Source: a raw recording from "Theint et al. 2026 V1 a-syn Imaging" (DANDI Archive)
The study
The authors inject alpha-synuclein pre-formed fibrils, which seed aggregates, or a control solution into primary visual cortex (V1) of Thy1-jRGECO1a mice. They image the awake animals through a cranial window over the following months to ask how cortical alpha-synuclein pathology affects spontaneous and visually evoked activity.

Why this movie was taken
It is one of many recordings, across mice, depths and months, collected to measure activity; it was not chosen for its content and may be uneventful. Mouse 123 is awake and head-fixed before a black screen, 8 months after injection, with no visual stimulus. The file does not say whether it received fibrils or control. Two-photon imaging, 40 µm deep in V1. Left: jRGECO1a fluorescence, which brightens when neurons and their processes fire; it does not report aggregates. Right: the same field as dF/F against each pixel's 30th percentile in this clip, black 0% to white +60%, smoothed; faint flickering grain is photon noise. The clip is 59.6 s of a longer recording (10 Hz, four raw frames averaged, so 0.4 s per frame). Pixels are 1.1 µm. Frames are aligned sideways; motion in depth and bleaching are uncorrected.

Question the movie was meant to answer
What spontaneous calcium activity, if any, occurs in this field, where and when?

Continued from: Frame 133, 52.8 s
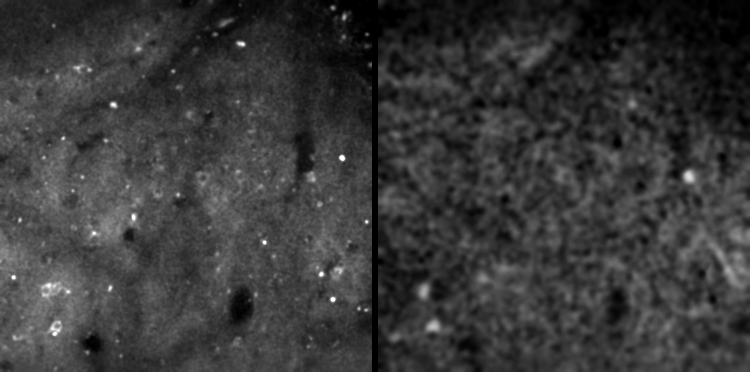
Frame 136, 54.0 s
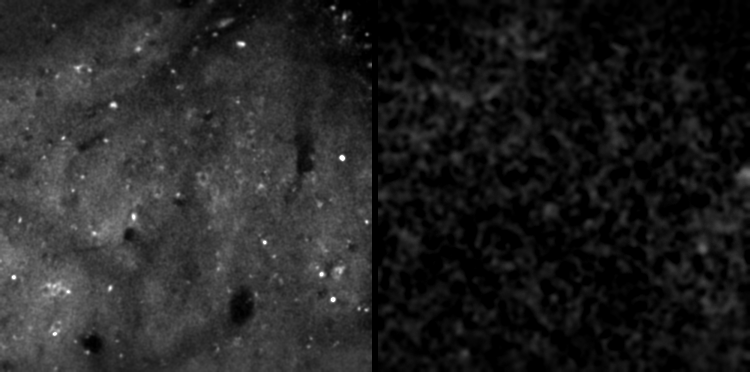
The neuron or cut process at the lower end of the vessel-like gap clears calcium after its second burst. Its dF/F falls from about 55% at 52.8 s to 46% at 53.2 s, while the surrounding neuropil is still raised, then to 14% and baseline by 54.0 s. That stepwise decay is what calcium clearance would give.

The lower-left ring and the cluster above it also decay in steps, to about 27-29% at 53.2 s and baseline at 53.6 s, and the dendrite-like streak at the lower right fades through 23% and 10%. Their shared timing follows the mat, so these cells and processes were probably driven by the same input, and movement is not needed to remove them.

An upper-central profile brightens briefly at 53.2 s, to about 44%. The ring above the lower-right puncta rises to 33% at 53.6 s and is still at 26% at 54.0 s against falling neuropil, a fair sparse transient. Neuropil stays elevated near 13% through 53.2 s, falls to 5% by 53.6 s and is near reference at 54.0 s. This takes two frames, as waning shared input and clearance would. The edge profile is weakly raised.

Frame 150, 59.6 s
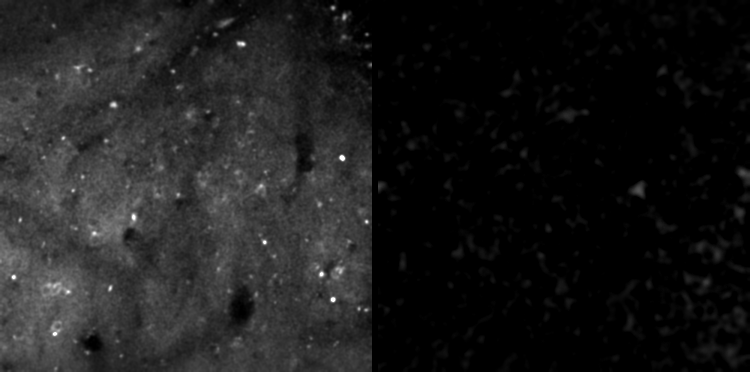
The upper-left territory becomes strongly active at 55.2-55.6 s. The ring below the upper-left puncta, which fired at 4.4 s, reaches about 105% dF/F, and a profile at the top of the same territory about 109%. The neuropil around them rises to 25-29% while central tissue stays near 7-11%. The border is sharp and follows the oblique dark band, probably a surface vessel, and all of it has largely subsided by 56.0 s. Joint activity of cells and neuropil confined to one territory points to local or regionally organised input.

The small cell or cut process at the lower end of the vessel-like gap fires twice more, about 50% at 54.8 s and 61% at 56.8 s, falling to baseline between and after. With 51.6 and 52.8 s, this makes four transients at one site in about 5 s, consistent with repeated bursts.

The edge profile reaches 59% at 54.8 s and decays through 38% and 23%, as calcium clearance would. Short shared neuropil rises follow at 56.8 and 58.0-58.4 s. By 59.6 s nearly all neuropil is below reference, with two weak spots, right of centre and upper-central. Overall, the clip supports sparse transients in small neurons and processes, alongside shared and regional neuropil activity.

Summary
Superficial V1 here contains apical tufts and incoming axons together with many ring-like profiles that are probably small somata. Spikes and synaptic input admit calcium, jRGECO1a brightens, and the signal fades with a half-decay near 0.4 s in V1 neurons (PMC4846379). Many small cells and processes fired at different times. A central ring peaked at 3.2 s; the ring below the upper-left puncta fired strongly at 4.4-5.2 s, with its dendrites, and again at 55.2-55.6 s. An upper-central profile held above 70% from 10.4 to 11.2 s, and the lower-left ring jumped at 11.6 s, decayed through 13.2 s and fired again at 29.6-30.0 s and later. The touching pair of rings was active from 31.6 to 36.4 s, each member on its own schedule. The profile at the lower end of the vessel-like gap fired four times between 51.6 and 56.8 s. The neuropil rose in short shared pulses of about 10-16%, for example at 11.6, 18.8, 22.0, 29.6, 31.2, 36.0, 39.2 and 52.8 s, and at 55.2 s mainly in the upper-left territory. Inert puncta stayed constant through these pulses, so shared calcium activity explains them better than depth movement. The clip ends with the neuropil low.

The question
The movie answers this largely. It shows sparse, brief transients in small cells and processes across the field, mostly out of step but sometimes joined by several cells, as at 18.4, 29.6 and 51.6 s. Their decays, commonly halving in roughly 0.4-0.6 s, match the indicator. It also shows field-wide neuropil pulses and, at 4.4 and 55.2 s, neuropil activity largely confined to the upper-left territory. Three limits remain. The tissue shifted sideways by 0.3-0.4 µm near 11 s, 21-24 s and 26.8 s, so focus may have changed slightly then. The fastest neuropil falls outpace the indicator's usual decay, and their cause is unresolved. With no record of pupil or running, a link to arousal is a guess. The low dF/F of the vessel gaps is not evidence either way, because the display damps dim pixels. Nothing here can be attributed to alpha-synuclein, since the treatment is unknown.

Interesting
1. Ring-like profiles with dark nuclei, roughly 10 µm across, lie only 40 µm deep, several in clusters, and some brighten together with a process. They are probably somata, which is unexpected where layer 1 neuropil should dominate. They could be upper layer 2 cells in thinned or compressed cortex, or labelled layer 1 cells. A structural z-stack from the pia, then histology for neuronal and interneuron markers, would test this.

2. The upper-left territory, beyond the oblique dark band, twice became active with little change elsewhere, each time with its ring-like neuron firing near 100% dF/F. It may receive its own input, or the neuron's own dendrites may add to it. In another mouse model, fibril-seeded cortex showed more spontaneous activity and synchrony (PMC8643497), but nothing here shows that this applies. Confidence is high that the event is regional and low about its cause. Longer recordings with volumetric imaging, pupil and running measurements, and known treatment would test it.

3. Compact bright puncta persist throughout without following the neuropil, some beside ring-like cells. jRGECO1a puncta co-localise with the lysosomal marker LAMP-1 in mouse cortex (PMC4846379), so lysosomal indicator is the likely identity, with lipofuscin possible at this age. Spectral or lifetime imaging, matched unlabelled mice, and post-mortem LAMP1 and phospho-synuclein staining would distinguish these and test any link to pathology.

